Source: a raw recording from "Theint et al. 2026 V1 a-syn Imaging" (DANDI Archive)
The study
Lewy body dementias involve alpha-synuclein aggregates in cortical neurons and impaired visual perception. The authors inject primary visual cortex (V1) of Thy1-jRGECO1a mice with alpha-synuclein pre-formed fibrils, which seed aggregates, or a control solution, and image the awake mice through a cranial window over the following months.

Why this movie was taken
It is one of many recordings of spontaneous and visually evoked activity. Mouse 458, head-fixed, faces a black screen 1 month after injection; the file does not say which injection it received. Two-photon imaging, upper layers of V1. jRGECO1a, a red calcium indicator, brightens in neurons and their processes when they fire; it does not report aggregates. Left: fluorescence, fixed contrast. Right: same field, dF/F against each pixel's 30th percentile in this clip, black 0% to white +114%; faint flickering grain is photon noise. Pixels 1.1 µm. The clip is about 60 s (150 frames, 0.4 s apart, each averaging 4 raw frames at 10 Hz) from a 3000-frame recording, so very brief events are blurred. Frames are rigidly aligned; motion in depth remains and bleaching is uncorrected. Nobody selected it for its content.

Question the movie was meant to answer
Without a visual stimulus, which neurons in this field are active, how often, and are they active together or separately?

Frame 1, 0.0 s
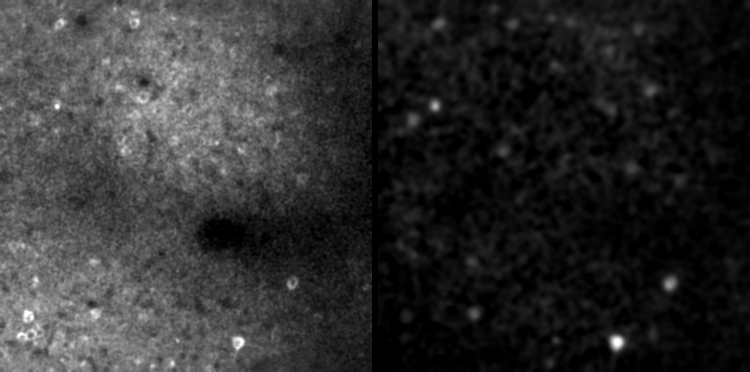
This is a patch of upper-layer V1 in an awake mouse, where Thy1-driven jRGECO1a labels mainly excitatory pyramidal neurons (PMC6181368). Several cell bodies appear as rings because the indicator fills the cytoplasm and is largely kept out of the nucleus. Between them lies neuropil, a mesh of dendrites and axons too fine to resolve, and the large dark patch is probably the shadow of a blood vessel. When a neuron spikes, voltage-gated channels admit calcium, which binds the indicator and brightens it; the signal then outlasts the spikes as calcium is pumped out. With only a black screen ahead, firing should come mostly from recurrent cortical input and behavioural state, so the recording can test whether cells fire sparsely and independently or together. It cannot show aggregates, or which injection this mouse had.

Strong somatic activity is sparse at this moment. One soma near the lower edge is more than 100% above its own baseline, a ring-shaped neighbour is moderately raised, and a compact spot at upper left, perhaps a dendrite in cross-section, is also active. A few other cells are faintly raised, and the neuropil sits about 6% above baseline, so weak diffuse activity accompanies them. The bright cluster at lower left barely changes in dF/F, so its brightness probably reflects indicator level or resting calcium rather than current firing.

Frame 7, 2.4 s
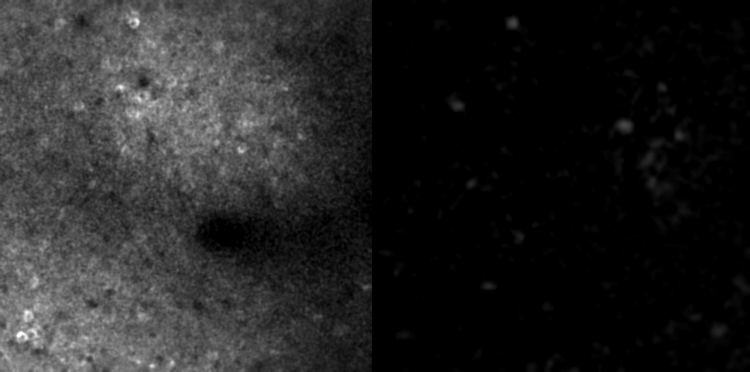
Different neurons take turns firing, each in a brief calcium transient, so activity in this stretch is mostly staggered. The soma near the lower edge is clearly dimmer by 0.4 s and near baseline by 0.8 s, while its ring-shaped neighbour fades even faster. This fits a short spike burst ending as calcium is cleared: in V1 of Thy1-jRGECO1a mice the signal halves in about 0.11–0.18 s once a response ends (PMC6181368), so one 0.4 s frame can hold most of a decay. At 0.8 s one cell in the lower-left cluster flares within a single frame and is mostly back down by 1.2 s, so being bright at rest does not mean that cell is silent.

Some activity overlaps locally: two spots in the upper field are active together at 1.2 s, the second joining one frame later, and a small group near the bottom edge brightens at 1.6 s. Shared input could explain this, but so could chance.

The neuropil, slightly raised at first, falls by 1.6 s to a few percent below its baseline while the rings and other fixed structure stay the same. Shared synaptic and axonal activity probably waned. By 2.4 s only faint transients remain, including a new one in the upper field.

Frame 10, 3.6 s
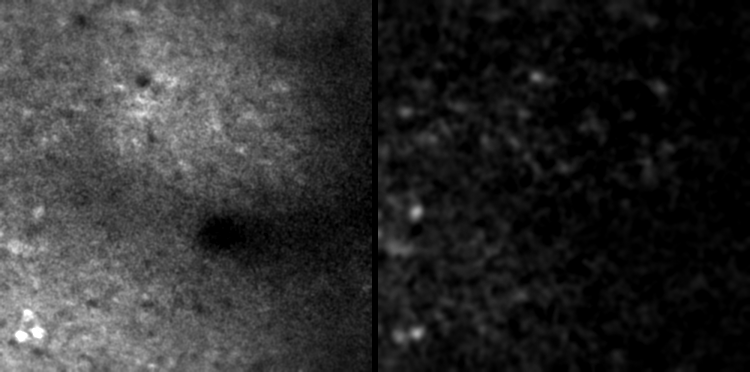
The brain probably shifted under the objective just after 2.8 s, likely because the mouse moved, so the brightening that follows can't be read as firing alone. Up to 2.8 s the neurons are nearly silent, with only faint transients. By 3.2 s neuropil around and above the lower-left cluster rises, while tissue on the far side of the vessel shadow barely changes. The cluster's somata change from rings to filled discs, as expected if the plane leaves the indicator-poor nucleus and cuts the cytoplasm above or below it. The ring-shaped cell near the upper edge also fades from view.

Two cluster cells brighten by 3.2 s and stay raised; a soma above them is faint at 3.2 s and strong at 3.6 s, joined by a patch beside it. That soma may be firing, since it keeps brightening after the shift, but it could also be entering focus. Movement and arousal can raise V1 activity in mice, so both may contribute; this is not yet evidence of synchronous firing.

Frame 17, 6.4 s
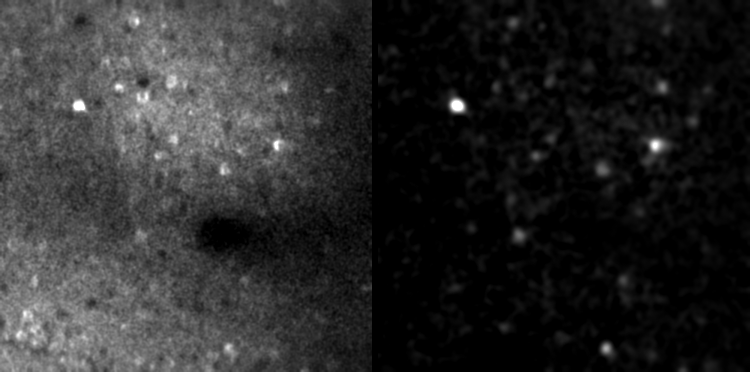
Neurons now fire mostly in staggered turns, with some local overlap, while the tissue stays at its shifted depth. The lower-left cluster's rings reappear by 4.4–4.8 s, yet fixed dark structures remain poorly matched through 6.4 s, so recovery is incomplete. One cluster cell rises to about twice its baseline at 4.0 s, after the shift, and fades by 4.8 s, so part of its brightening was probably firing, not only focus.

A soma beside the small dark spot in the upper field, possibly a vessel in cross-section, is strongly active at 4.0 s. It stays bright to 4.8 s, falls by 5.6 s and rises again at 6.0 s before dimming to a faint ring, which fits repeated bursts, each followed by calcium clearance. A soma above the cluster flares at 4.0 s and is gone by 4.8 s.

Two neighbours of the upper soma brighten by 4.8 s, perhaps through shared input, though one event can't exclude chance. Most have faded by 5.6 s. At 6.4 s a previously faint soma to their left flares within one frame, as does another across the upper field, while the neuropil is back at baseline. That argues against a field-wide synchronous event.

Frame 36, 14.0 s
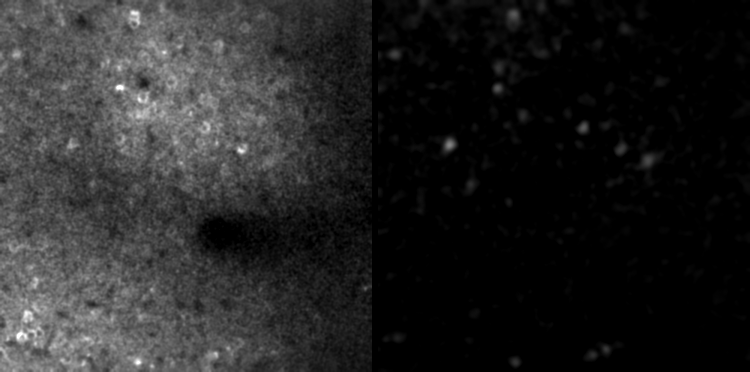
The neurons pass through a quiet spell, then a weak shared episode on which strong, cell-specific bursts are staggered. The two cells that flared at 6.4 s are low by 7.6 s, though one briefly returns at 8.0 s. A soma touching the small dark spot stands out at 7.6 s and is back to its resting ring by 8.8 s, when the tissue has also returned to its earlier depth.

A soma above the vessel shadow fires strongly at 10.0 s. At 10.4 s about half a dozen upper-field somata, including the cell right of the dark spot, are moderately raised with the lower-edge soma, and neuropil lifts about 4%. Rings and other fixed structure hold steady, so this is better evidence of co-activity than the movement at 3.2 s. Common input or arousal could cause it.

Different cells then peak in turn: two at 11.6 s, one above the shadow at 12.0 s, one in the upper field at 13.2 s and several at 13.6 s. The lower-edge soma, already active at 0.0 s, fires strongly again from 12.4 to 13.2 s, the first clear recurrence. The compact cell between the shadow and the lower-left cluster is moderately raised at 12.0 s. Neuropil is low again by 14.0 s.

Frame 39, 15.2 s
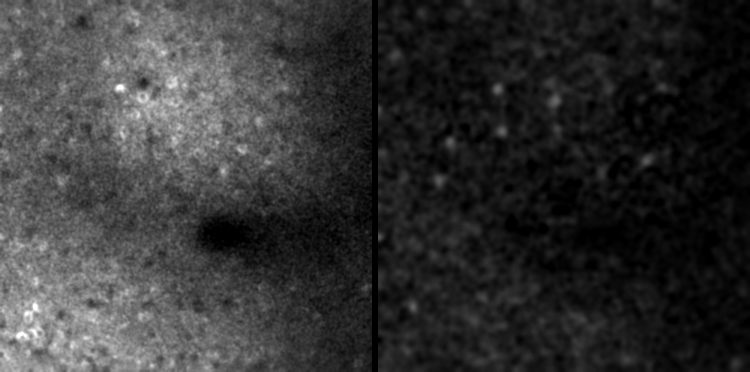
The neurons shift from a few separate transients to a weak, widespread rise in neuropil with little strong somatic firing. Two upper-field somata stand out at 14.4 s; one is near baseline by 14.8 s, while the other declines more slowly, so they don't share one time course. A soma between the vessel shadow and the lower-left cluster is weakly raised at 14.4 s and mostly gone one frame later, consistent with a brief burst. The tissue seems to shift slightly at 14.4 s, so these small signals are less certain.

By 15.2 s neuropil is about 9% above baseline, most clearly toward the lower left, yet only a few somata are modestly active. Fixed structure is back in register by then and the rings below the dark spot and in the cluster are clear, so refocusing is a poor explanation. Diffuse input to many dendrites and axons, perhaps linked to arousal, could do this without driving most cells strongly. In mouse V1, neuropil signals are coherent over at least 200 µm while individual neurons follow them only loosely (PMC5519560).

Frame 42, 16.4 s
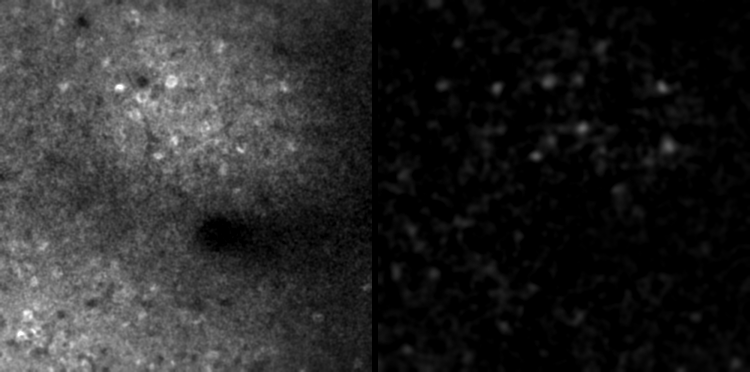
The neurons' weak shared rise persists in the upper field to 16.0 s, with a small group of somata active on it, then collapses. Lower-left neuropil falls first and upper-field neuropil is back at baseline only at 16.4 s, so the diffuse drive was brief and not uniform across the patch.

The soma beside the small dark spot, which was strongly active at 4.0 s, brightens and fills in at 16.0 s, then dims to a clear ring by 16.4 s. A neuron below the vessel shadow is raised at 15.6 and 16.0 s and gone one frame later, as a short burst would be, while two on the left flare at 16.0 s and are already fading. About nine somata are moderately active at 16.0 s and half as many at 16.4 s, when two far across the upper field appear together.

Somatic activity therefore rises and falls with the neuropil here, as shared input would produce, although each cell keeps its own timing. The rings below the dark spot and in the cluster persist; a slight shift at 16.0 s could affect the weakest signals, but it does not explain the larger ones.

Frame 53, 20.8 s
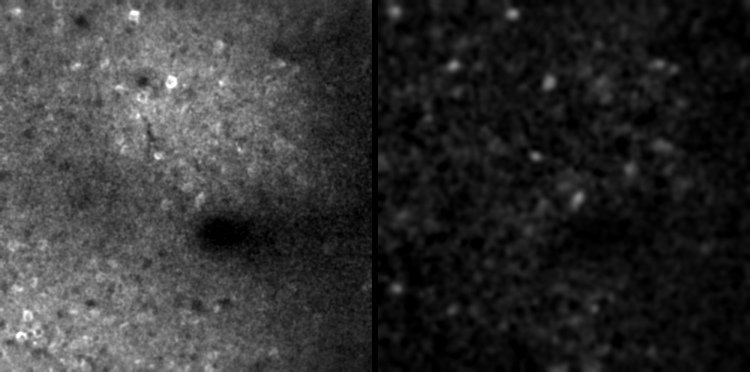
The neurons again fire mostly in turns, with one cell bursting twice. A few somata near the lower edge and one at the left edge are raised at 17.2 s and largely quiet by 18.0 s. By then a soma between the small dark spot and the vessel shadow is strongly active, having started at 17.6 s. It falls by 18.8 s, then climbs again to an equally strong peak at 19.6 s and is faint by 20.0 s. It therefore fires two separate bursts about 1.6 s apart, each cleared within two or three frames.

Two neighbours on its left are raised at 18.8 and 19.2 s, just as the second burst begins, and are nearly gone by 20.0 s, when a soma across the upper field peaks. The neighbours skip the first burst but overlap the second, so shared input could link the three on that occasion.

At 20.8 s neuropil rises broadly, by about 8%, with modest somatic signals, including a second soma beside the dark spot. The ring just below that spot and the lower-left rings persist throughout, so these signals are more likely to be firing and diffuse synaptic drive than a change of focus.

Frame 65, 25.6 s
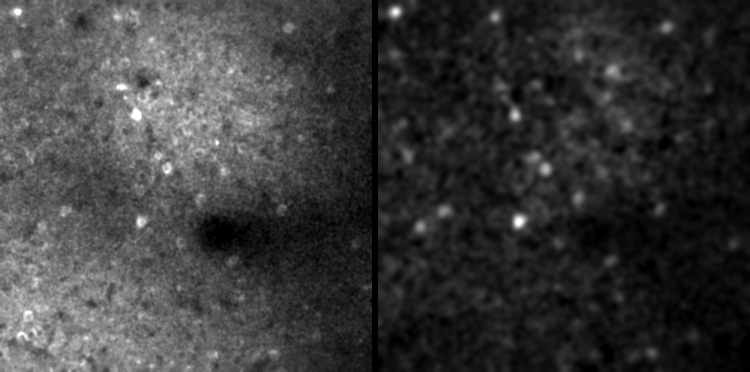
The neurons pass through a quieter spell, then a scattered co-activation, and end in one of the largest shared rises so far. Neuropil drops at 21.2 s and stays only mildly raised, about 4–6%, through 24.0 s, while the upper-field and lower-left rings persist.

At 22.4 s the soma touching the small dark spot is one of the few raised; it stays a clear ring through 23.2 s, which supports firing. Then about ten somata, mostly in the upper field, are active together at 23.2 s on the mildly raised neuropil. Many have faded by 24.0 s, as short bursts would. By 24.8 s other cells are active, including a close pair at the lower edge, one of them strongly.

At 25.6 s neuropil jumps to about 14% above baseline with more than a dozen somata, the strongest between the vessel shadow and the upper-left field. Fixed structure stays in register and the rings beside the dark spot and in the cluster remain, so a shared increase in input, perhaps with arousal, explains this better than movement in depth.

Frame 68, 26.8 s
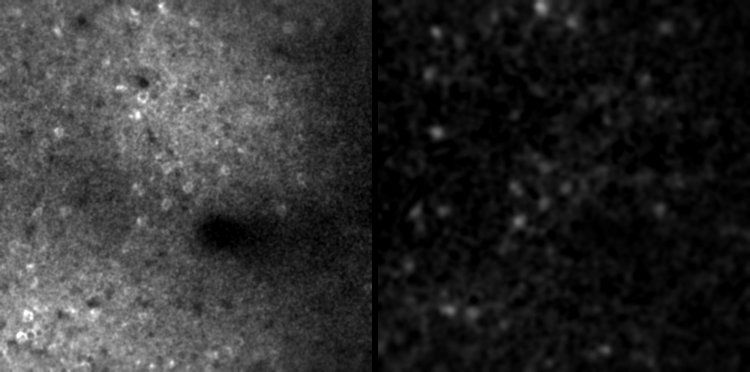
The neurons sustain the broad rise for two more frames, with somata peaking at different times on it, and then quieten together. Neuropil eases at 26.0 s but stays about 10% above baseline through 26.4 s, and the soma beside the vessel shadow stays strongly active over the same frames, so it probably keeps spiking while the shared drive lasts. A soma just above the shadow peaks at 26.0 s, as a brief burst would. One farther across stays bright through 26.4 s, and its neighbour nearer the shadow builds gradually to a peak then. These different time courses argue for cell-specific firing on top of common input.

By 26.8 s nearly all of them have dimmed within one frame and neuropil has dropped by half. A shared end to the drive followed by calcium clearance can do this: in Thy1-jRGECO1a mice the signal halves in about 0.11–0.18 s (PMC6181368), well inside one 0.4 s frame. The rings just below the small dark spot and in the lower-left cluster look alike before and after, so movement in depth is not needed.

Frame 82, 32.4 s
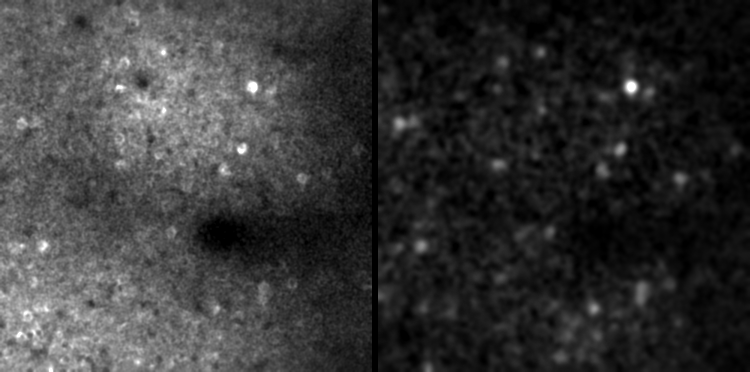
The neurons pass through near silence, fire in separate turns, then dip and rise again together. At 27.6 s almost no soma is active, although the rings are clear, so the quiet is probably real. One upper-field soma bursts alone at 28.0 s and is low one frame later.

At 28.8 s two upper-field somata and one lower-left cluster cell are raised. At 29.2 s the recurring lower-edge soma and one upper-field soma peak together with a modest neuropil lift; both are falling by 29.6 s, when another beside the small dark spot flares. The persisting rings favour cell-specific bursts over refocusing.

By 30.4 s these cells and the neuropil are very low, while a different cluster cell is active. Neuropil is raised about 9% at 31.6 s with few strong somatic signals, suggesting that diffuse drive waned and returned, perhaps with arousal.

At 32.4 s one upper-field soma is intensely active, consistent with strong spiking, among more than a dozen weaker ones. The cluster rings and fixed dark structures stay in register, so this is probably real co-activation that follows the neuropil by about two frames.

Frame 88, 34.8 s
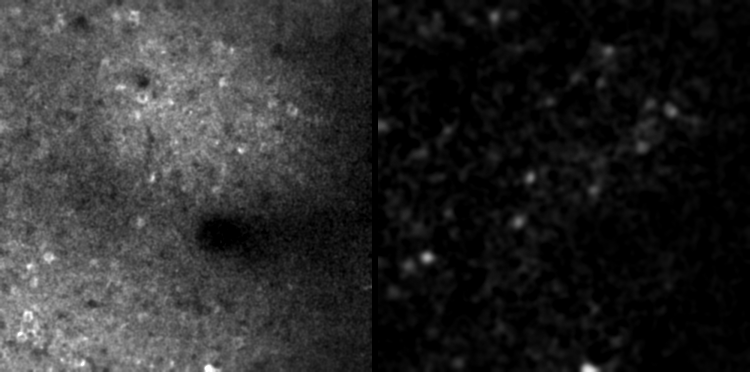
The neurons go through the strongest episode so far, with large somatic transients that peak one after another on a raised neuropil, then fall quiet together. At 32.8 s the intense upper-field soma is still active as a soma above the vessel shadow, another beside the shadow and one near the left edge flare. The cell beside the shadow drops sharply by 33.2 s, when a soma next to the small dark spot peaks. Another above the shadow follows at 33.6 s. Close to a fifth of the somata that can be followed are active in each of these frames, more than independent firing would be expected to give. The staggered peaks suggest a shared excitable state, perhaps from arousal or recurrent input, with cell-specific spike timing.

The lower-left rings and fixed dark structures persist through most of this, so firing explains these strong signals better than refocusing. Faint strands around the brightest soma at 32.8 s may be its dendrites filling with calcium.

By 34.4 s the large somatic signals have gone, while neuropil is still about 7% up; it reaches baseline near 34.8 s, as if the drive tapered off. A bottom-edge cell strengthens by 34.8 s, so it fires largely independently.

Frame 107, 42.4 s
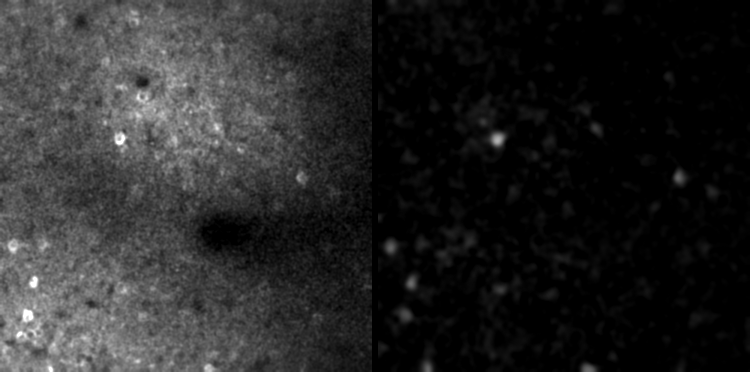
The neurons fall into their deepest lull so far, show one brief shared rise, then return to firing separately. Neuropil drops to about 10% below baseline at 35.6 s and the bottom-edge soma active at 34.8 s is quiet, when almost nothing else is raised. The lower-left rings and the ring beside the small dark spot stay clear at 36.0 s, so this lull probably reflects little firing. A few scattered cells flicker at 36.4 s, and at 37.2 s a single soma to the right of the cluster stands out.

By 38.4 s neuropil is broadly raised, most clearly toward the lower left, with about ten moderately active somata. Those reference rings persist, favouring shared synaptic drive, perhaps with arousal.

The rise has subsided by 40.0 s, leaving a strong upper-field soma and a weaker one beside the vessel shadow. After another lull at 41.2 s the bottom-edge soma fires strongly again at 42.0 s and is half faded by 42.4 s, when a soma below the dark spot is active with weaker signals in a few left-side cells. The bottom-edge neuron can thus be recruited repeatedly, and without a broad rise in neuropil.

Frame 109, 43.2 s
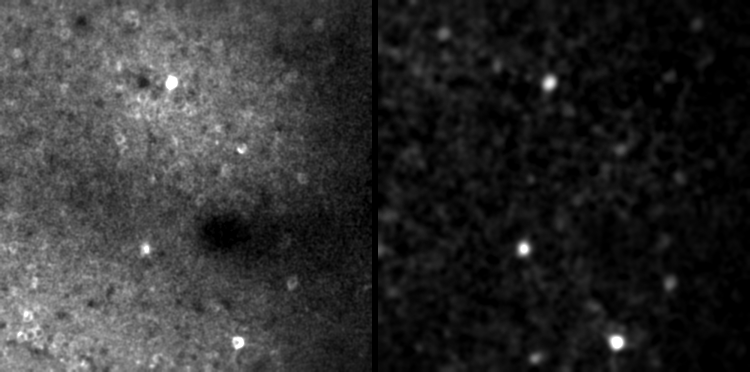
The active set of neurons turns over almost completely within two frames, and three widely separated cells then rise together. The soma below the small dark spot drops sharply by 42.8 s, which fits calcium clearance after a burst, and the left-side cells fade with it.

A soma just right of the dark spot, a compact one between the vessel shadow and the lower-left cluster, and one near the lower edge are all modestly raised at 42.8 s and strongly active by 43.2 s. This two-step rise suggests that spiking began around 42.8 s and continued. The cell right of the spot fired strongly at 4.0 s and the lower-edge one at 0.0, 12.4 and 29.2 s, so these are frequently active neurons; the compact cell and the lower-edge one also overlapped weakly at 12.0 s.

Neuropil rises broadly with them, to about 7% above baseline by 43.2 s, so they fire within a shared rise, but the strong recruitment is selective. Matching onsets could reflect common input to a sparse, scattered group, though chance remains possible. The reference rings and fixed structure hold steady, favouring firing over refocusing.

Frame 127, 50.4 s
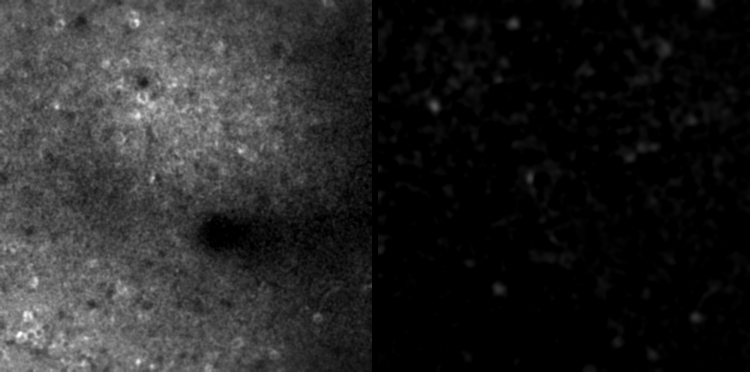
The neurons break up their three-cell co-activation during a shared rise, fire in smaller groups, and then recruit all three cells again. Two of the trio stay strong at 43.6 s while the compact cell fades, and by 44.4 s all are lower although neuropil stays about 9% up. A lone upper-left soma fires strongly at 45.2 s. At 45.6 s two adjacent upper-field somata are strongly active with a distant one below the small dark spot, probably the cell that fired at 42.4 s. All are quiet by 46.8 s, as expected after short bursts.

From 48.0 s neuropil is near or below baseline, yet a soma at the bottom edge is strongly active through 49.2 s in two bursts, so it fires without broad drive. The lower-edge soma peaks at 48.4 and 48.8 s. At 48.8 s the cell right of the dark spot and, for one frame, the compact cell are moderately raised with it, so the trio overlaps again, this time on low neuropil. Selective shared input becomes more plausible.

At 50.4 s almost everything is quiet while the reference rings persist, so this is probably a real lull.

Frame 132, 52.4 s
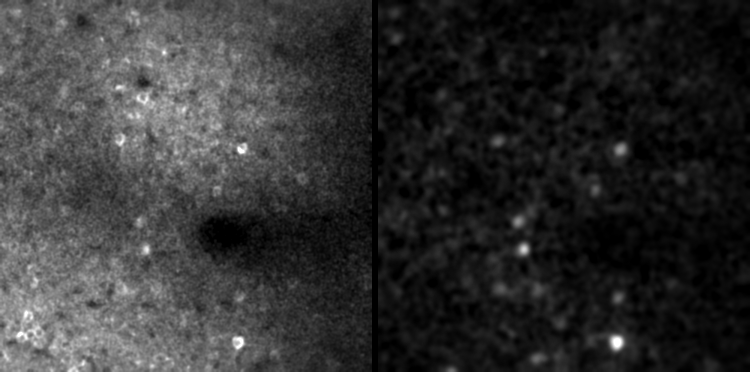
The neurons leave the lull through staggered firing, then two members of the earlier trio become active together again. A soma at the bottom edge begins to rise at 50.8 s, peaks at 51.2 s and is nearly gone one frame later, as a brief burst would be. A soma above the vessel shadow flares at 51.2 s and fades more slowly to 52.0 s, fitting continued weaker spiking as much as calcium clearance, then strengthens slightly. Near the lower edge, a spot with a short tail, perhaps a soma and dendrite, is active at 51.2 and 51.6 s.

By 52.4 s the lower-edge soma and the compact cell flare within one frame, with a weaker neighbour just above the compact one, as neuropil rises broadly by about 8%. The cell right of the dark spot stays low, so membership changes, but the lower-edge and compact cells have now overlapped at 12.0, 43.2, 48.8 and 52.4 s, which makes some shared input more plausible. The reference rings and fixed structure are unchanged, favouring firing.

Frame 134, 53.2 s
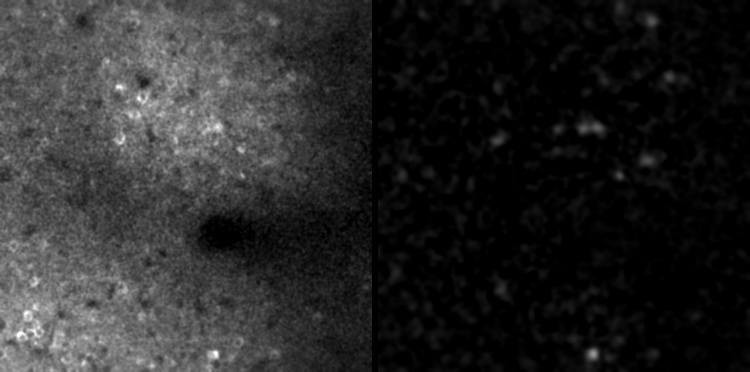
The neurons hand activity from the recurring pair to a single, strongly firing cell, then fall toward a low-activity state. By 52.8 s the compact cell is almost at baseline and the lower-edge soma has dimmed to a ring, as expected when calcium is cleared after a burst. Meanwhile a soma to the right of the lower-left cluster, not the one active there at 37.2 s but a neighbour above it, jumps from modestly raised to very bright. Peaking a frame after the pair, it may share some input with them but has its own spike timing.

By 53.2 s that cell is nearly back to its resting ring and neuropil has returned to baseline, leaving only modest upper-field signals and a different soma active at the bottom edge. Losing about four-fifths of the signal in one 0.4 s frame is fast but plausible, since jRGECO1a in Thy1 mice halves in about 0.11–0.18 s after a response (PMC6181368). The lower-left rings and the ring beside the small dark spot persist, supporting a real fall in firing rather than a change of focus.

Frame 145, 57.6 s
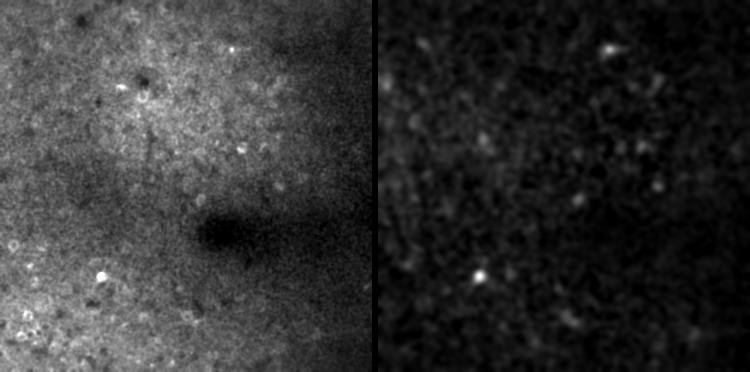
The neurons emerge from near silence through small, quickly changing active groups, ending with one strong burst on raised neuropil. Neuropil is about 9% below baseline at 53.6 s, and at 54.0 s almost nothing is active although the lower-left rings are clear, so this lull was probably real. At 54.4 s the compact cell fires moderately with one of an adjacent upper-field pair, while its lower-edge partner stays quiet, so the two do not always fire together. The upper pair is active together at 54.8 s and largely faded by 55.2 s, while a soma on the far side of the vessel shadow strengthens.

At 56.0 s four neighbouring somata above and to the right of the lower-left cluster are moderately raised, as local shared input could produce. All have faded by 56.8 s, when a soma above the vessel shadow stands out. The lowest of the four returns at 57.2 s and is intensely active by 57.6 s, so it probably fires in separate bursts rather than following its neighbours.

Neuropil rises with it to about 9% above baseline, most on the left, suggesting diffuse drive. The cluster's rings and other fixed structure persist, so a change of focus is an unlikely cause.

